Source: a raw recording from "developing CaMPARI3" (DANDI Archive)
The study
CaMPARI is a calcium sensor that violet light converts permanently from green to red while calcium is high. Its fluorescence also dims reversibly when it binds calcium (opposite sign to GCaMP). Candidate variants were expressed in mice with viral vectors and compared by two-photon imaging of visual cortex.

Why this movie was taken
It is one of many recordings made to compare variants; nobody chose it for what it shows, and it may be uneventful. Living mouse phpV9-6, CaMPARI1 variant 9 from a retro-orbitally injected PHP.N-capsid virus, 950 nm, 150 µm deep by the recording's name, during visual stimulation (type and timing not stored). Left: fluorescence. Right: same area, fall below each pixel's 85th percentile in noise units (white = dimming). Clip 0-59.6 s, 150 frames 0.4 s apart, each averaging 12 raw frames (3540-5339 of 9640). A 172x172 px crop of a 512x512 field, enlarged 2-fold; crop and excerpt were placed using the authors' traces, not at random. Smoothed in space and time; fixed contrast; motion and bleaching not corrected. Flickering mottle is noise; tissue movement, bleaching, stray light or vessel shadows can also show. Scale unknown.

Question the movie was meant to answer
Does the sensor's fluorescence change locally during the recording, and if so where, when and for how long?

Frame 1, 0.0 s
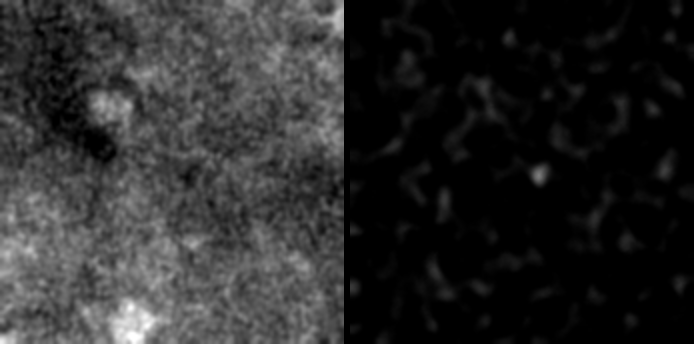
The tissue is the upper layers of mouse visual cortex, 150 µm down, where neurons carrying CaMPARI1 variant 9 lie in neuropil, the felt of dendrites, axons and synapses. When a cortical neuron fires, voltage-gated channels let calcium into its soma and dendrites; pumps and buffers then clear it over hundreds of milliseconds to seconds. In CaMPARI, calcium-bound calmodulin grips its target peptide and reversibly dims the fluorophore, so an active cell should darken and then recover. Violet light would make the change permanent, but lasting loss is not the readout here. The experiment probes whether visually driven activity dims particular cells, and for how long.

At the start, two compact bright bodies, probably neuronal somata rich in sensor, stand out from diffusely labelled neuropil. One borders a dark, unlabelled strip that is probably a blood vessel or its shadow. Neither soma shows clear dimming, so neither is reporting a strong calcium rise now, though each is compared only with its own brighter moments. Across the neuropil the dimming map holds faint mottle at noise level. One small spot between the cells is slightly stronger; it could be calcium in a small process, but a single frame cannot separate that from noise.

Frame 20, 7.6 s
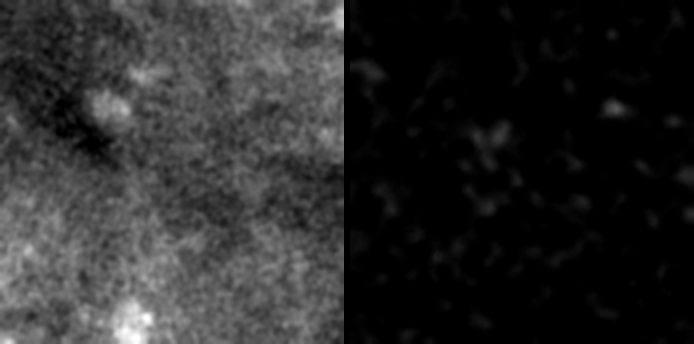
Neither labelled soma reports a clear calcium rise in these 7.6 s. The lower soma holds its brightness. The upper soma dips by about 4% between 1.6 and 3.2 s, when a faint, incomplete ring of dimming lies over it, and it is back by 4.0 s. Calcium entering with a few spikes could do this. However, patches of plain neuropil fluctuate about as much, and the original CaMPARI lets go of calcium slowly (PMC6202339), so such a brief dip is more likely noise. Layer 2/3 neurons are known to fire sparsely, so silence this long is unremarkable. Stimulus timing is unknown, so this cannot be called a failure to respond.

The neuropil also shows no lasting local change. The spot between the cells is gone by 1.2 s and does not return, which makes noise the likelier reading, though a brief calcium rise in a small process is not excluded. The faint patches that follow, including one at 7.6 s, shift from place to place rather than building up. A short bright streak beside the upper soma, perhaps a dendrite, varies slightly in clarity, as noise or small shifts in focus could cause.

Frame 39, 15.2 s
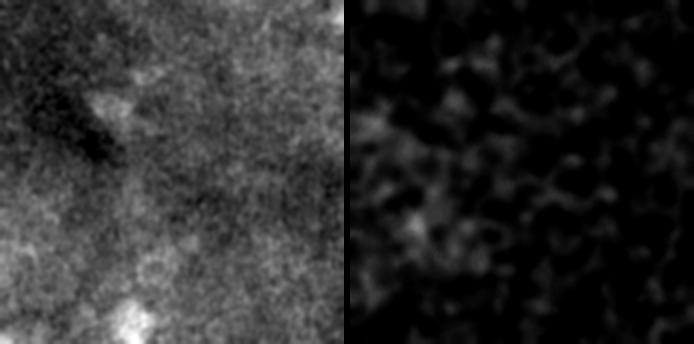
The neuropil on the vessel side, between the two bright somata, begins to dim together. Faint mottle persists to 12.8 s, then patches strengthen by 14.0 s and merge into a broad, uneven area by 15.2 s, more coherent than the earlier flicker. Shared calcium entry into many dendrites and axons could do this, since neuropil pools their activity.

A shift of the tissue in depth is at least as likely. Over the same seconds a faint ring sharpens above the lower soma, well beyond noise. It is probably another neuron, with sensor in its cytoplasm and little in its nucleus, coming into focus. The dark strip beside the upper soma also covers about a tenth more area by 15.2 s. Calcium would not reshape a vessel shadow. Widening of the vessel, absorbing more light, could add to the loss; in mouse visual cortex even plain GFP, which does not sense calcium, dims when vessels widen (PMC12119086).

The lower soma stays bright. The upper soma begins to dim from 14.8 s, first on its vessel side, but this is not yet a cell-shaped response. Whether the dimming reverses with the ring and shadow will help separate these causes.

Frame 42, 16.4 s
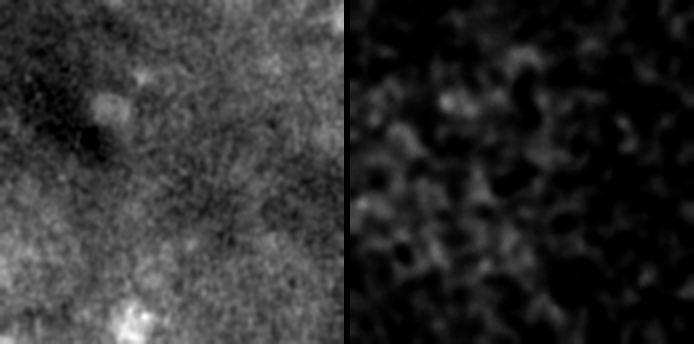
The neuropil's dimming deepens on the vessel side and spreads inward, while the tissue's structures partly settle. The ring-shaped neuron above the lower soma loses its sharp rim, and the vessel shadow stops growing, so the focal plane is probably drifting back. If the plane shift alone had caused the loss, the dimming should be reversing too. Instead only its strongest focus fades after 15.6 s, while the vessel-side neuropil falls to about 4% below its brightest level and patches reach a little further from the vessel. That leaves room for calcium entering many processes, or for more blood in vessels above the plane, though the plane may not have fully returned.

The upper soma now dims as well, by about 6% of its brightness before the episode, and by 16.4 s the loss covers both its vessel side and its far side. Calcium binding the sensor through the cell body would look like this, but so would the soma partly leaving focus. The lower soma stays bright, losing little more than the neuropil around it.

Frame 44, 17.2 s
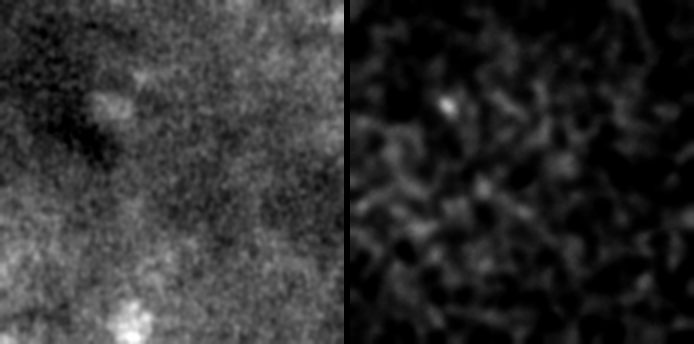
The upper soma reaches its lowest brightness and then starts to recover from one side. By 16.8 s it has lost about 7%, against roughly 3% in the neuropil beside it, and the loss covers the whole cell body. By 17.2 s the side away from the vessel is partly bright again, while a stronger spot remains at the vessel-side edge. A soma-wide fall is what calcium entering during spikes should give, so a calcium rise is possible. A sideways slip fits poorly, because nothing brightens at the opposite edge and the tissue holds its position. The soma leaving focus remains an alternative, since the neuron above the lower soma was changing focus moments earlier. The fall is also small: a few patches of plain neuropil dip as far below their surroundings.

The neuropil on the vessel side is still patchily dim, but faint patches now reach the far side too. That makes a response confined to one group of processes less convincing and a tissue-wide cause, such as blood volume or depth, more likely, though widespread neuropil activity remains possible. The lower soma stays bright.

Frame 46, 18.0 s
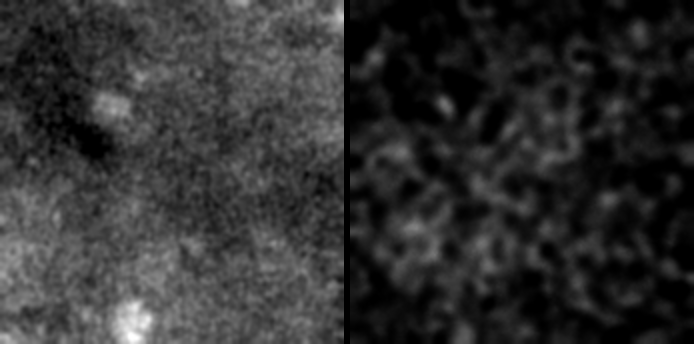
The neuropil reaches the deepest point of this episode while the upper soma recovers. At 17.6-18.0 s the tissue as a whole is about 2% dimmer than just before the episode, with the vessel side lowest and the far side now clearly involved, but with no cell-shaped focus. Sustained activity in many processes could do this. More blood above the plane or an incomplete return of focus could too, since the loss is roughly larger where labelled tissue is brighter.

The upper soma brightens quickly. Its vessel-side spot weakens slightly by 17.6 s and clearly by 18.0 s, and most of the cell's loss is regained in about a second, long before the neuropil turns. The soma is therefore not simply following its surroundings. The original CaMPARI unbinds calcium slowly (PMC6202339), so so fast a recovery fits poorly with calcium clearing and better with focus or noise, although a small, brief rise is not excluded.

The lower soma stays bright. A faint dim spot at its edge by 18.0 s is no stronger than the neuropil around it.

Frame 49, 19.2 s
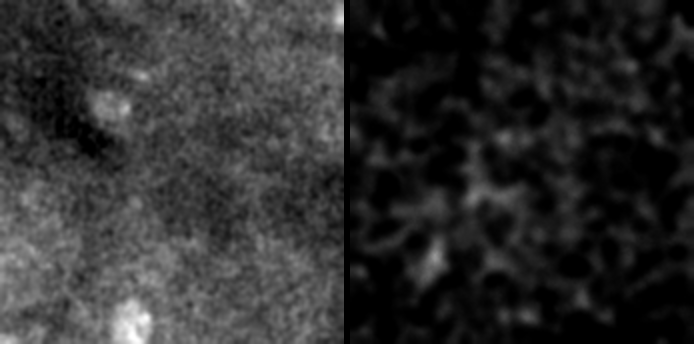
The neuropil is now recovering: its dimming thins to scattered patches over 1.2 s, faster on the vessel side than on the far side. Bleaching should not reverse, so it was probably not the main cause. Calcium clearing from many processes could recover this fast, and so could blood volume returning to normal or the focal plane settling. The structures give no strong sign of movement now: the upper soma's outline varies no more than noise would make it, and the tissue holds its position. The edge spots on both somata have faded by 18.8 s, and neither cell shows soma-wide dimming.

Two foci outlast the general recovery: a branched patch midway between the somata, and a compact one on the vessel side, nearer the lower soma, that strengthens slightly from 18.4 s. Local calcium in dendrites is possible, but no matching branch or cell body stands out in the fluorescence, and smoothing can join noise into such shapes and carry it across neighbouring frames.

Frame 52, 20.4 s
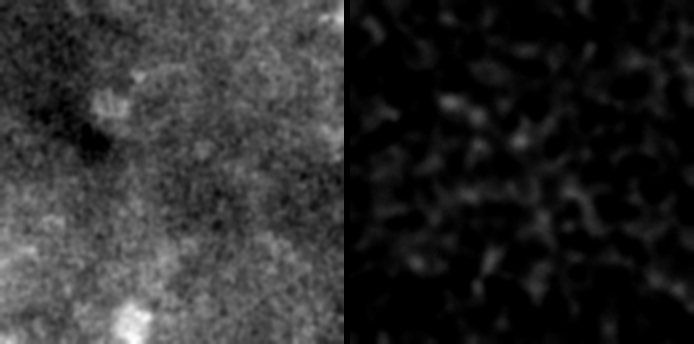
The neuropil has nearly finished recovering: by 20.4 s its dimming is back to little more than the faint, scattered mottle seen before the episode, roughly six seconds after it began. The two foci I singled out do not last. The branched patch stretches into a thin band by 19.6 s and then fades, while the compact one, strongest near 19.2 s, weakens, slides toward the vessel side and breaks up. Calcium in a fixed dendrite should fade in place, so a changing position suits noise better.

The upper soma dims again as the neuropil clears. It becomes paler by about 2% on both its sides around 20.0-20.4 s, and a faint oblique dim patch crosses it, splitting into two spots near its edges by 20.4 s. A small calcium rise is possible, but a loss this size lies within ordinary fluctuation. By 20.0 s the short streak beside the soma seems to extend into a thin, curved process, probably a dendrite or axon, although the streak itself does not brighten, so a depth shift is not established. The lower soma shows no clear dimming.

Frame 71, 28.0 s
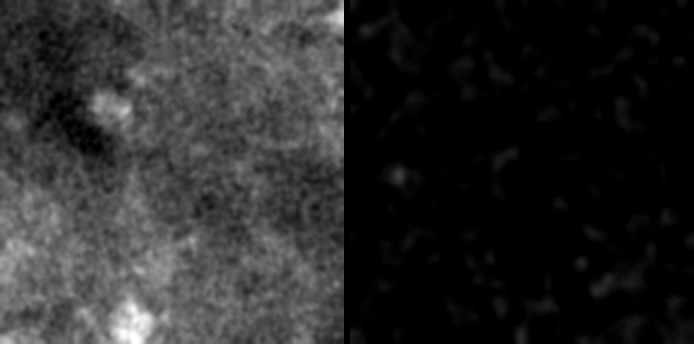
The neuropil completes its recovery, the vessel side before the far side. Weak patches still cluster on the far side at 21.6 s, when the vessel side is already bright again, shrink toward that edge by 22.8 s and are gone by 24.0 s. The dimming therefore leaves the tissue in the same direction as it came, clearing last where it arrived late. Calcium clearing later from those processes could cause the lag, but so could blood volume changing at different times in neighbouring vessels, or the brain tilting as it settles. After a slight rise in mottle at 25.6 s, the map is nearly empty by 28.0 s, so the sensor has regained its bright state and bleaching has taken little so far.

The upper soma regains its brightness by about 23 s. The streak beside it brightens to 23.2 s and then shrinks to a spot and short streak near 27.6 s, without any broad dimming, so its changes do not track the neuropil. The vessel shadow keeps its size. Neither soma shows a calcium response, and the small spot near the vessel at 28.0 s is probably noise.

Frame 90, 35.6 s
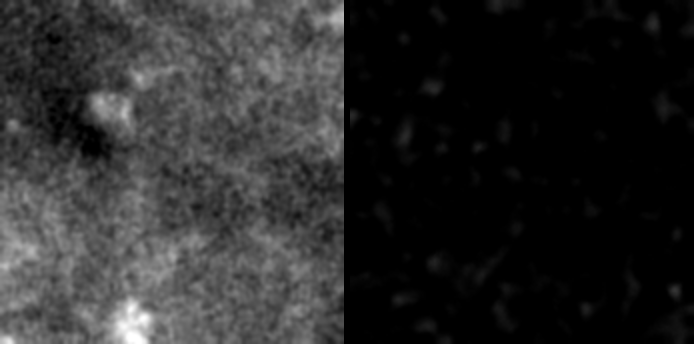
The neuropil and both labelled somata stay bright for these 7.6 s, so their calcium is probably near rest and most of the sensor unbound. The neuropil in fact climbs about 1% to the brightest level so far, near 32-34 s, which argues against much bleaching. The dimming map holds only faint mottle that changes place between frames, and is nearly empty at 33.2 s. The spot near the vessel at 28.0 s is gone by 29.2 s, as expected of noise, though a brief rise in a small process is not excluded.

The tissue's structures are also steady. The thin process beside the upper soma lengthens and shortens a little, about as much as plain neuropil fluctuates, and any sideways movement is a small fraction of a cell's width. The ring-shaped neuron above the lower soma stays a diffuse patch without the sharp rim seen as the earlier dimming began. A depth shift therefore probably accompanied that onset and has not recurred. It remains one explanation of the earlier episode, with blood volume and neuropil calcium not ruled out.

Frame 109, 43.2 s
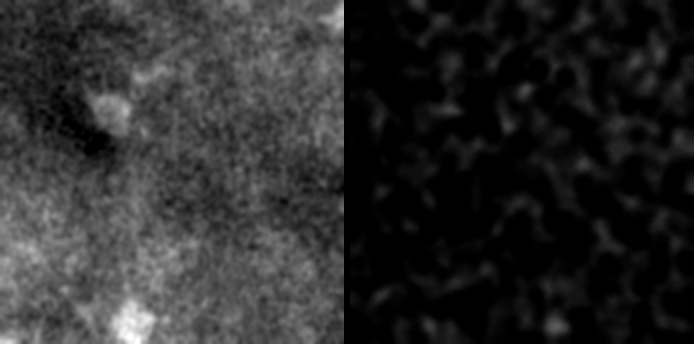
The neuropil begins to lose fluorescence again, weakly and over most of the tissue rather than in one cell. Its dimming is near noise level until 38.0 s, rises at 39.2 s, eases at 40.8 s, then becomes a fine mesh of patches by 42.0-43.2 s. The mesh is denser on the side away from the vessel, whereas the earlier episode began between the somata. Low-level calcium entry into many axons and dendrites could do this, but so could blood-volume changes or a small fall in collected light that lifts ordinary noise into view. The easing at 40.8 s argues against steady bleaching alone.

One far-side patch, near the same place from 39.2 to 40.8 s, changes outline and breaks up by 42.0 s, so a fixed active cell is unlikely.

The lower soma stays bright. The upper soma looks slightly paler by 43.2 s, with a faint spot near its vessel-side edge no stronger than the surrounding mesh, so neither cell shows a convincing response. The thin process still varies, but the somata keep their general shapes, so any shift is smaller than before.

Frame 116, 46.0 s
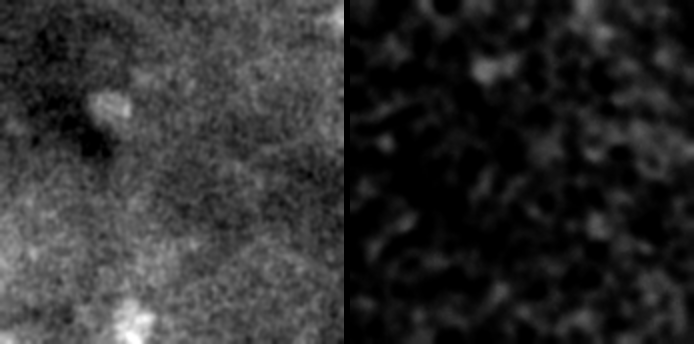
The neuropil dims again, soon after an incomplete recovery. The mesh from my last note eases by 44.0-44.8 s, but the far side stays about 2% down. The dimming then spreads and strengthens through 45.2-46.0 s, mostly on the far side, where the loss passes 3%. Calcium entering many axons and dendrites is possible, as is more blood above the plane, which dims two-photon signals without any calcium change (PMC12119086). The upper soma, a little broader than usual at 43-44 s, returns to its usual outline by 44.8 s. That could mean a small depth shift just before the dimming, but the tissue holds its position sideways and the evidence for movement is slight.

The clearest focus has a visible partner: the thin process beside the upper soma fades by about 6% between 44.8 and 46.0 s, twice the loss of the neuropil around it, and a patch of dimming, faint at 45.6 s, strengthens right over it. Calcium in that process would dim it in this way. Its brightness has varied nearly as much without any neuropil dimming, however, so slipping out of focus or noise is as likely. Both somata stay bright, with no cell-wide dimming.

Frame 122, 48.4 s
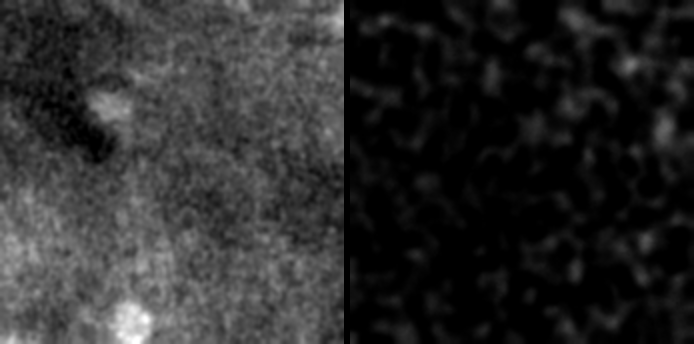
The neuropil is recovering from its second dimming: the mesh thins unevenly from 46.8 s and by 48.4 s is sparse near the vessel, with weak patches left on the far side. Calcium clearing from many processes could do this in two seconds, and the reversal again argues against bleaching alone. Falling blood volume would look the same.

The thin process beside the upper soma does not recover with it. It stays about 6% below its brightness before the episode through 48.4 s, and the patch of dimming over it persists to about 47.6-48.0 s before it thins. A loss that stays on one labelled structure for over two seconds suits calcium in a dendrite better than roaming noise does, but the process slipping out of focus would also stay in place. Nothing else here decides between them: the upper soma holds its brightness, and its outline varies only as noise would make it.

Two far-side foci stand out as the rest clears. One holds its place from about 47.2 s; the other strengthens from 47.6 s while changing outline. Neither matches a clear cell, so small-process calcium is only possible. Both somata lack cell-wide dimming.

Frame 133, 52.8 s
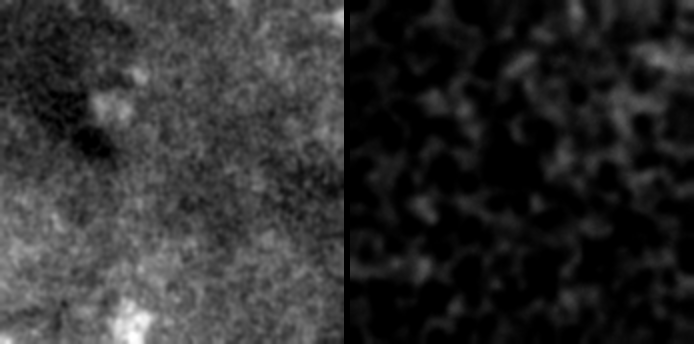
The neuropil recovers only partly from its second dimming, then dims again. Near the vessel it is almost bright at 49.2 s, but the far side is still about 2.5% down. The mesh rises slightly around 50.0-50.4 s and becomes broader by 52.0-52.8 s, strongest on the far side, where the loss reaches about 3.5%. The patches change shape and join differently between frames, so none marks a fixed active cell. Calcium entry into many processes could do this, but so could more blood above the plane or a small depth shift.

The two far-side foci I noted do not last: one is gone by 49.2 s, while the other weakens near its place and is lost by about 51.2 s. A decaying calcium signal in a small process is possible for the second, but no structure supports it.

The upper soma pales by about 3% from 50.8 to 52.8 s, on both its sides and more than the neuropil beside it, while the streak next to it contracts to a compact spot. A modest calcium rise in the cell is possible, but patches of plain neuropil dip as far, and a process and soma leaving focus together would also fit. The lower soma shows no convincing response.

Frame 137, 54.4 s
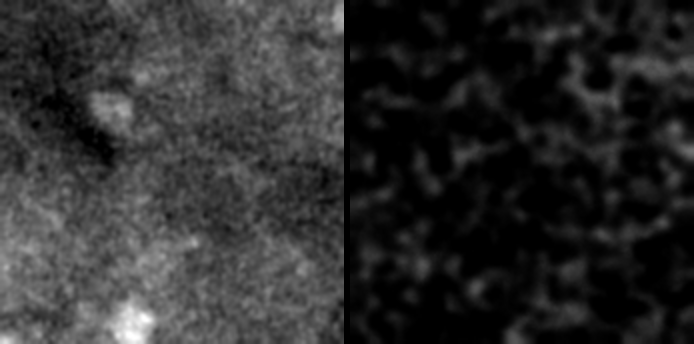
The neuropil stays dimmed for these 1.6 s, and near 53.6 s its loss is about as deep as the peak near 46 s. The mesh remains densest on the far side, where one branched patch holds until 53.6 s, then partly reshapes by 54.0-54.4 s into a curved band around an undimmed gap. Calcium in the cytoplasm around a nucleus could look like this, but no labelled cell stands out there, and noise joined by smoothing is likelier. Shared calcium entry into many processes also remains possible, as does more blood above the plane.

The upper soma stays dim as a whole until about 54.0 s and then brightens by 54.4 s, although the neuropil around it is still down. Its recovery is therefore its own rather than its surroundings'. A small calcium rise ending in the cell could do this, but the change is only 2-3%, as large as some patches of plain neuropil show, and a focus change is equally possible. The elongated dim patch near the old streak is lost by about 53.6 s, although the compact spot there does not recover, so that patch did not simply track the process. The lower soma shows no clear dimming.

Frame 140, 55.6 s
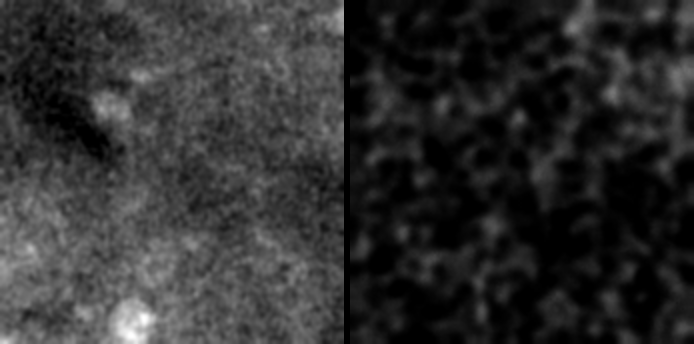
The neuropil's dimming eases slightly at first and deepens again by 55.6 s, when a fine mesh covers the vessel side as well as the far side. The far side is still the dimmer, by about 1%, so the loss has grown everywhere rather than evened out. Calcium entry into many processes could do this, though more blood above the plane, a small fall in collected light or a depth shift would look the same. The curved band around an undimmed gap breaks up by 55.2 s, so it probably did not mark a neuron's cytoplasm; noise remains likelier. The new far-side patches have no matching cell either.

The upper soma regains its brightness by 54.8 s and then pales by about 3% by 55.6 s, as the streak beside it lengthens again. The vessel shadow looks broader only because everything is dimmer; relative to the tissue it keeps its size. A change of focus is possible, but so is ordinary fluctuation. A faint, narrow dim streak reaches the lower soma at 55.2-55.6 s. It covers only part of a still-bright body, so noise is likelier than somatic calcium.

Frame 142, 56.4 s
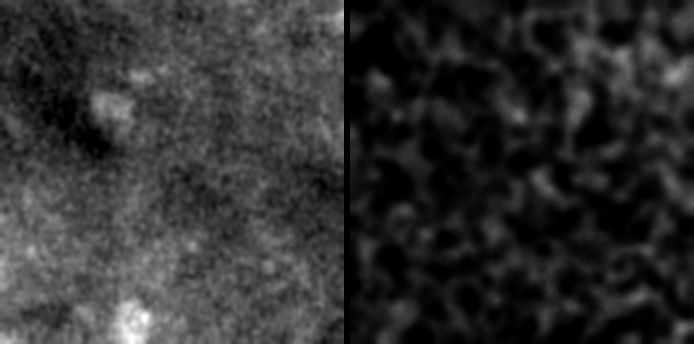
The neuropil's dimming at 56.0 s matches the deepest point of the first episode, nearly 4% below the tissue's brightest level. The strongest loss is on the far side. One elongated patch there, only a faint trace at 55.6 s, strengthens by 56.0 s, then holds its place with a tapered tail to 56.4 s. A compact focus near the far edge also brightens in the dimming map. Calcium filling a dendrite could make a tapered, stationary patch, but no labelled process is visible beneath it, and 0.8 s is short enough for temporal smoothing to prolong noise.

The upper soma stays pale at 56.0 s and partly brightens by 56.4 s. Its outline and the streak beside it change too little to show that the tissue has moved. The vessel shadow becomes slightly smaller by 56.4 s, so the vessel in the plane is not widening as the neuropil dims, although vessels above it could be. The narrow dim streak at the lower soma is gone by 56.0 s and no soma-shaped dimming follows, favouring noise over calcium.

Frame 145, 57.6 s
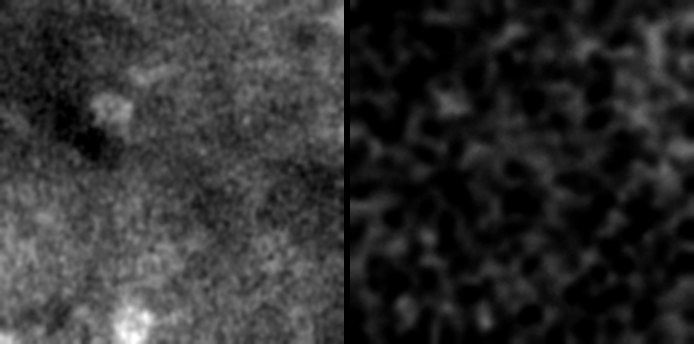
The neuropil's dimming eases slightly over these 1.2 s but stays strongest on the far side. The tapered patch from my last note holds its place to 56.8 s, blurs by 57.2 s and has nearly gone by 57.6 s, and the compact focus near the far edge fades too. Calcium clearing from a dendrite could fade in place like this, but no labelled process appears there, and the new far-edge streak has no visible partner either.

Both somata gain a faint dim spot by 57.6 s, one toward the vessel side of the upper soma and one within the lower. Calcium entering both cells together is possible, but each spot covers only part of a soma, and the lower one is barely stronger than the mottle. The upper soma brightened to 56.8 s before paling again, one of several such swings of a few percent. These could be small calcium rises, focus changes or noise, and its outline does not settle which. Whether the spots spread through the cells would help decide.

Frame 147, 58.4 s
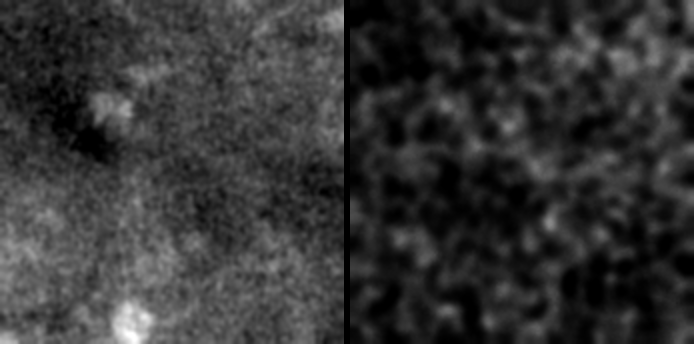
The neuropil dims to its deepest level so far, reversing the easing in my last note: the mesh thickens by 58.0 s and clearly by 58.4 s, mostly on the far side and between the somata. The tissue as a whole is now about 4.6% below its brightest level, more than in the first episode. Calcium entering many axons and dendrites could add this within a second, and so could more blood above the plane or a shift in depth. A thin curved process, probably a dendrite or axon, seems to come into focus on the far side, but the tissue does not move sideways.

The upper soma's dimming spreads. The vessel-side spot holds through 58.4 s while the side away from the vessel dims too, so the loss now covers most of the cell, a little more strongly than in the neuropil beside it. Calcium rising through the soma would do this, but most of the fall is shared with the tissue around it. The lower soma's spot does not spread and matches its surroundings, which weakens the idea of both cells firing together. A compact focus between the somata strengthens from 58.0 s, but no labelled structure lies there, so calcium in a small process is only possible.

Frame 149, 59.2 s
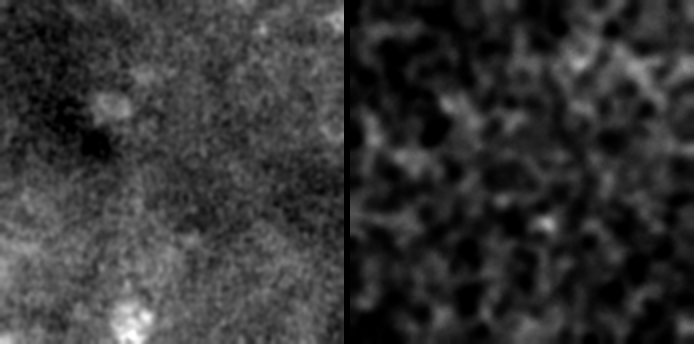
The neuropil remains at its deepest dimming, nearly 5% below the tissue's brightest level, and the loss gathers into coarser patches instead of clearing. On the far side, one patch stretches into an oblique band by 59.2 s. The thin curved process nearby shrinks to a spot, but the band lies beside it, so it is not clear calcium in that process. Shared calcium entry, more blood above the plane, changing light collection or movement in depth could all contribute.

The upper soma becomes paler still, and its dimming now lies over both sides of the cell, stronger than in the neuropil beside it. A modest calcium rise is possible. However, the extra loss is only a few percent, patches of plain neuropil show as much, and the cell leaving focus would look the same. The lower soma stays bright apart from the loss it shares with its surroundings.

The compact focus between the somata holds its place throughout these 0.8 s, which would fit a small active process, but smoothing can hold noise in place that long and no labelled structure lies there. So far, the sensor shows broad dimming lasting seconds, reversed fully only once, but no convincing somatic response.

